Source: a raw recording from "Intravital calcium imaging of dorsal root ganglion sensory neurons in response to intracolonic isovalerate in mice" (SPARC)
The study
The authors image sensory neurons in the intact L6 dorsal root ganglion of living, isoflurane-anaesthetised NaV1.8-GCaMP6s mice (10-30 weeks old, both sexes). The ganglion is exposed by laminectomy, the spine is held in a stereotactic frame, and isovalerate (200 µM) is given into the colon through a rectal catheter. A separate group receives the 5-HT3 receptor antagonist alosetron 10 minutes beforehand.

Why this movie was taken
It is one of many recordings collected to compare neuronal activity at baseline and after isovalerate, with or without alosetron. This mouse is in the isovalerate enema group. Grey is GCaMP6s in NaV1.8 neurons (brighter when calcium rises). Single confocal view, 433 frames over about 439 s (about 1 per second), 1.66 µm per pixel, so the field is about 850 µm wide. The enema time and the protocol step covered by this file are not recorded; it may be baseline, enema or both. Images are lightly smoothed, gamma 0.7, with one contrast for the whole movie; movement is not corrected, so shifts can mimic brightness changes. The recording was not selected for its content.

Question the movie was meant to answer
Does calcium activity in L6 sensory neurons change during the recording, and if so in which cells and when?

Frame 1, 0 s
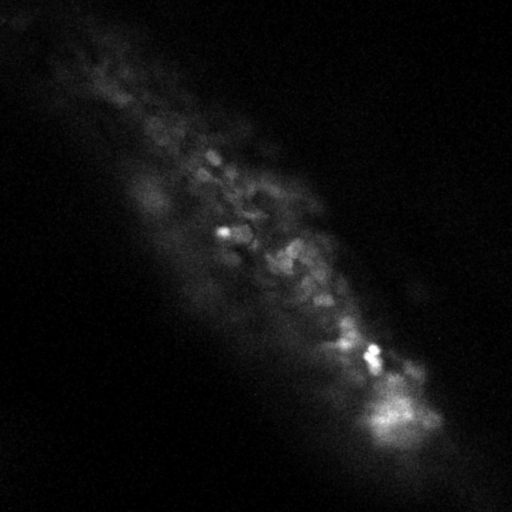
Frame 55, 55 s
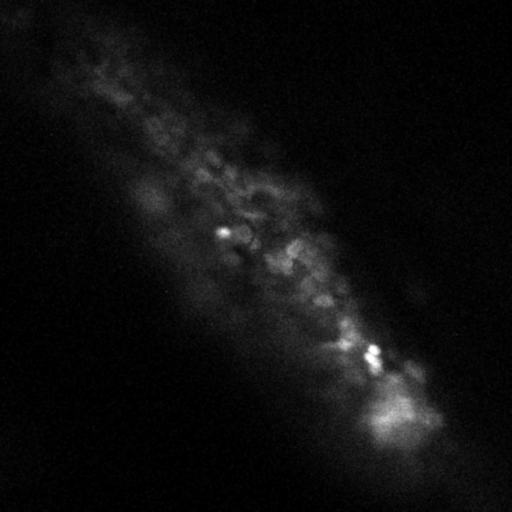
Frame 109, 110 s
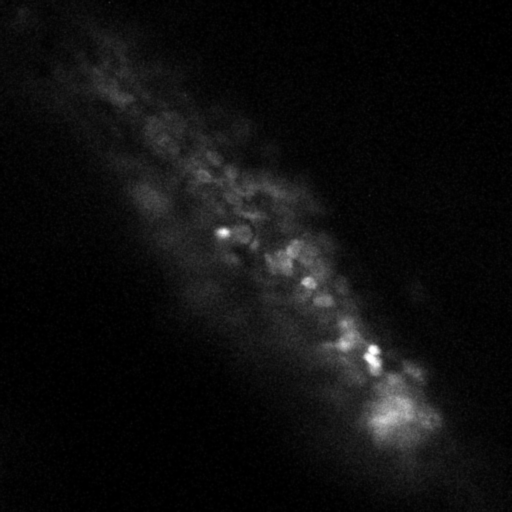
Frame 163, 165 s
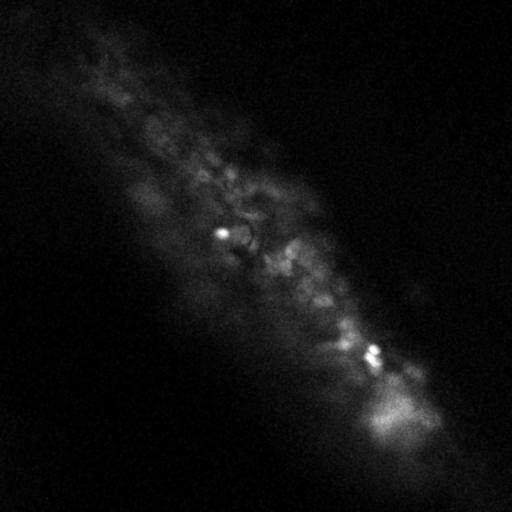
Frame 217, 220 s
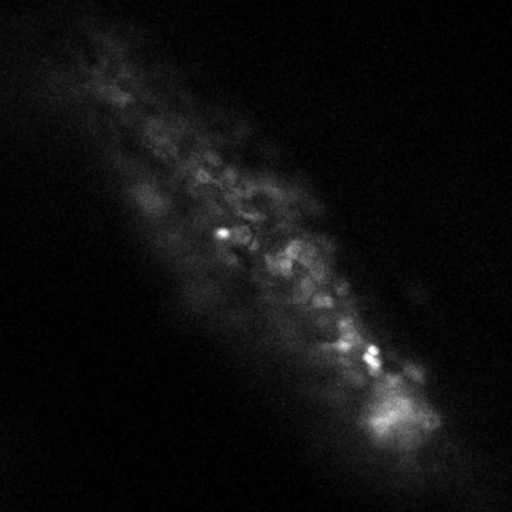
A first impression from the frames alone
One near-synchronous recruitment of distant, non-adjacent neurons in an otherwise asynchronous ganglion. Seen: at least eleven scattered somata start rising at about 70-74 s, mostly decay by 80-83 s, and several rise again at 82-91 s. The oval neuron, the steadily bright soma and the mid-ganglion burster do not join, which argues against movement or a light change. Nothing comparable recurs in the remaining 350 s. Inference: a single peripheral event (organ filling or contraction, catheter movement, muscle or skin stimulus) recruited afferents with a common target. This is the most likely place in the file for a stimulus time stamp, but no event log exists. Local electrical or glial coupling is less likely because quiet cells lie between the responders.

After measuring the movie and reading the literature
Scattered sensory neurons fire together, then partly again
In one recording from one anaesthetised mouse, twelve of 43 active sensory neurons, scattered over almost 0.7 mm of a ganglion, switched on within about three seconds of each other, and up to ten of them did so again over the next 45 seconds; what triggered them was not recorded.

What caused this event cannot be tested in this file: there is no stimulus log, organ pressure, tracer or vessel channel. What can be tested is whether it happened.

It did, once, in one mouse. Sensory neurons in a dorsal root ganglion usually fire independently, so a joint start needs explaining. After registration, 12 of 43 active cells began to brighten within four frames, at about 69-73 s; no shuffle of 3,000 reached that number. They span 680 µm and rise by 28-400%. One is weak and one is a blurred patch that may not be a single cell. Tissue outside the cells keeps its brightness and sharpness, and movement is small. Some things remain unexplained: the whole-frame mean rises 4-5%, rings around the cells rise, tissue similarity drops slightly, and five spots darken.

Could processing have made it? The movie is a single confocal view, not a projection, so stacked depths are not the cause, but out-of-focus light can blur neighbours. ROI detection used three-frame averaging, which can shift onsets by about a frame; timing was taken from unsmoothed traces. Neither would make 12 distant somata brighten together. The 8-bit, gamma-adjusted, smoothed export makes amplitudes approximate.

Two parts of the first account change. The joint start is spread over about three seconds. And the rest of the movie is not simply asynchronous: 10 of 12 cells rise again at 83-91 s (4 of 31 others) and 6 of 12 at 109-116 s (0 of 31). Later repeats near 127, 148 and 230 s do not survive correction. With the main event removed, the cells still correlate (0.160 against 0.007; shift-null maximum 0.080), fading after 240 s. A repeated firing order failed in two of five episodes and is dropped.

A shared peripheral drive is the best inference, about 65%. The responders are no more clustered than random active cells, with quiet ones between them. That differs from the adjacent-cell clustered firing after nerve injury, the nearest paper opened (PMC12140901). Colorectal afferents are scattered through L6 (PMC6513768), but bladder, skin, limb or catheter would fit equally. The event should not be used as an enema time stamp.

None of five other movies, including another female of the same group, contains an event of this strength. The record does not mention synchrony, and the probable paper could not be opened.

What is left as new is modest: a scattered, uninjured group that fires together and partly repeats, in one recording, cause unknown.

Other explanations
1. Movement, focus or light artefact: about 3%. Against: small shifts, unchanged non-ROI brightness and sharpness, increases confined to somata. For: 4-5% whole-frame rise, similarity drop, 5 decreases.
2. Chance overlap: below 1% for the main event (0 of 3,000 shuffles); not excluded for 127, 148 and 230 s.
3. Coupling or glial signalling inside the ganglion: about 8%. Against: 12 responders not clustered; satellite glia in naive mice not time-locked to neurons (PMC11024818). No blocker or glial channel.
4. Vascular or sympathetic 'clustered firing': about 10%. For: sporadic synchronous DRG events are published (PMC12140901), and laminectomy or perfusion change could act ganglion-wide. Against: those involve adjacent cells after nerve injury. No vessel channel, so untested.
5. Dorsal-root reflex or central drive: about 6%, untested.
6. Other or unresolved: about 7%.
Within the peripheral reading, repeated stimulation and after-discharge of the same afferents are about equally likely for the later episodes; the waning favours after-discharge.

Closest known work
Nearest opened: PMC12140901 (passages read), clustered firing in DRG in vivo. Same: several neurons fire together sporadically under anaesthesia. Differs: adjacent cells, nerve injury, tied to vessel motion. Left as new: a scattered, non-adjacent group of 12 in an uninjured L6 ganglion, re-firing together at 83-91 and 109-116 s, in one movie.
PMC6513768 (passages read) and PMC7991386 (passages read): scattered colorectal afferents in L6 imaged together during distension. Differs: ex vivo, known stimulus.
PMC5898788 (passages read): saline injection gives a brief burst of activity; later activity asynchronous; about 5% spontaneously active. Differs: L4, paw skin.
PMC11017743 (passages read): L4 spontaneous activity; notes only that coordinated patterns could be examined.
PMC6625980 (passages read): 4.3% of cells active under anaesthesia.
PMC6288476 (passages read): muscular afferents respond to contraction.
PMC11024818 (passages read): naive satellite glia not time-locked.
PMC5017920 (Kim 2016, coupled activation): not in the open collection, title only.

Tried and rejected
Artefact tests: artefact judged unlikely, with the unexplained items listed in the details. The low-threshold map (16 up, 18 down at the event; similar ups and downs in most windows) did not discriminate the event. Spatial clustering: none found. Fixed firing order: seen at 69-72, 82-88 and 108-111 s, failed at 127 and 230 s, dropped. Early/late populations: post hoc, partly confounded by raster timing, dropped. Event before frame 1, suggested by signals at 2-5 s: 3/12 vs 2/31, not claimed. The 12/12 vs 1/31 contrast: circular, not used as evidence. Other movies: no strong case in 5. Not run: whole-population segmentation including silent cells, so the fraction of all neurons recruited is unknown.

